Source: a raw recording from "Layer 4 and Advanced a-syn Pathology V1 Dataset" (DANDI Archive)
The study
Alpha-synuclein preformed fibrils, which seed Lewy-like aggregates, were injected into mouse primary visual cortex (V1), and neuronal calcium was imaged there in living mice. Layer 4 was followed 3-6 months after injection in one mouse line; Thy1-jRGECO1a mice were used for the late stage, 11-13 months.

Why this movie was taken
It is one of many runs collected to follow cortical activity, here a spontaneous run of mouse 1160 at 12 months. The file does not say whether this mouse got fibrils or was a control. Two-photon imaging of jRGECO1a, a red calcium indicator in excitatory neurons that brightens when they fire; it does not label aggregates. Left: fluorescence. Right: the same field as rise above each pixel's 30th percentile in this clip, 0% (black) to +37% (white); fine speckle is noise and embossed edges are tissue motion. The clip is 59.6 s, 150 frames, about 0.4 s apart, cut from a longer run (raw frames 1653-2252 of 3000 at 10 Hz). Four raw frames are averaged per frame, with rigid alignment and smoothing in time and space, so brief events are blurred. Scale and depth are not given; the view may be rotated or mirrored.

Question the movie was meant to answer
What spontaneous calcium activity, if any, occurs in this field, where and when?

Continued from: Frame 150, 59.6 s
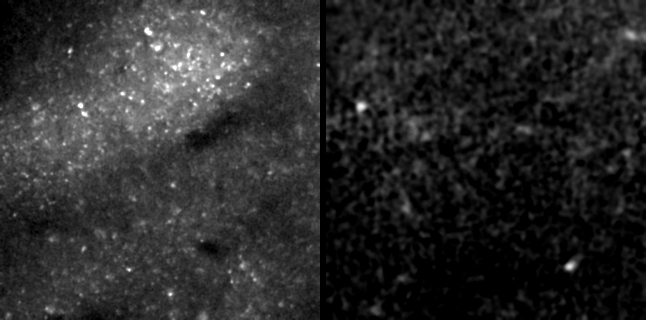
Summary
Excitatory neurons in this patch of visual cortex fire sparsely without imposed stimuli, on top of strong field-wide swings in neuropil calcium. Spiking admits calcium, jRGECO1a brightens, and the signal fades as calcium is cleared. Scattered cells joined staggered bursts lasting one to a few seconds, near 3-4, 8-9, 12, 15, 20-22, 26, 30, 41-42, 46-49, 51-53 and 55-56 s, usually as the neuropil rose. The neuropil swung by about 20% between lulls (near 2, 23, 43, 45 and, less deep, 54 and 57 s) and peaks. This fits shared synaptic input switching on and off, like up and down states, although neither the input nor brain state was measured. In the deep lulls nearly everything fell silent, apart from single sites.

The ring-shaped cell, probably a soma, joined several bursts from 8 s, stayed raised from 26 to 40.4 s, then fell silent within about 0.8 s. Later activity came mainly from other sites, many of which returned two or more times.

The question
Largely answered. Spontaneous activity clearly occurs: compact sites, some soma-sized, rise and fall at fixed places in the bright neuropil, along its flanks and in the dimmer tissue around both presumed vessels. At 0.0 s one site is active in a quiet field. At 15.2 and 30.8 s several sites, including the ring-shaped cell, are raised together. At 42.4 s isolated sites outlast a burst, at 55.6-56.0 s a last burst includes a probable pyramidal soma, and at 59.6 s a few sites are active. The broad neuropil swings are probably neuronal: fine bright points, probably lysosomal indicator that does not report calcium (PMC4846379), kept their contrast while the neuropil around them changed, which a focus or illumination change would not do. In other cortex, neuropil calcium follows the local field potential (PMC9950142). The movie does not settle what every small site is, the animal's state, or spike counts. Without known treatment, it cannot show an alpha-synuclein effect.

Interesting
1. Two soma-sized sites at opposite ends of the bright neuropil fire together at 47.6-48.4, 52.8-53.6 and 54.8-56.4 s (correlation 0.8, above every time-shifted control). The site beyond the lower presumed vessel and the body at the lower margin form a second pair (0.7). They could be ensembles with common input. Confidence is moderate, since each rests on a few events in one minute. Test: repeat the correlation over the full run and across sessions.

2. The ring-shaped cell stays active far longer than its neighbours, then stops quickly. It could be more excitable, strongly driven or unhealthy. Sustained elevation is fairly certain; the cause is not. Test: targeted patch recording, repeat imaging across days, and post hoc staining for phosphorylated alpha-synuclein.

3. Some sites peak as the neuropil falls, as at 16.4, 42.4, 47.6 and 53.2 s. Late spiking or slow calcium clearance could explain this. The timing is fairly certain; the mechanism is not. Test: faster volumetric imaging with a calcium-independent structural marker, plus local field potential and pupil or running records.

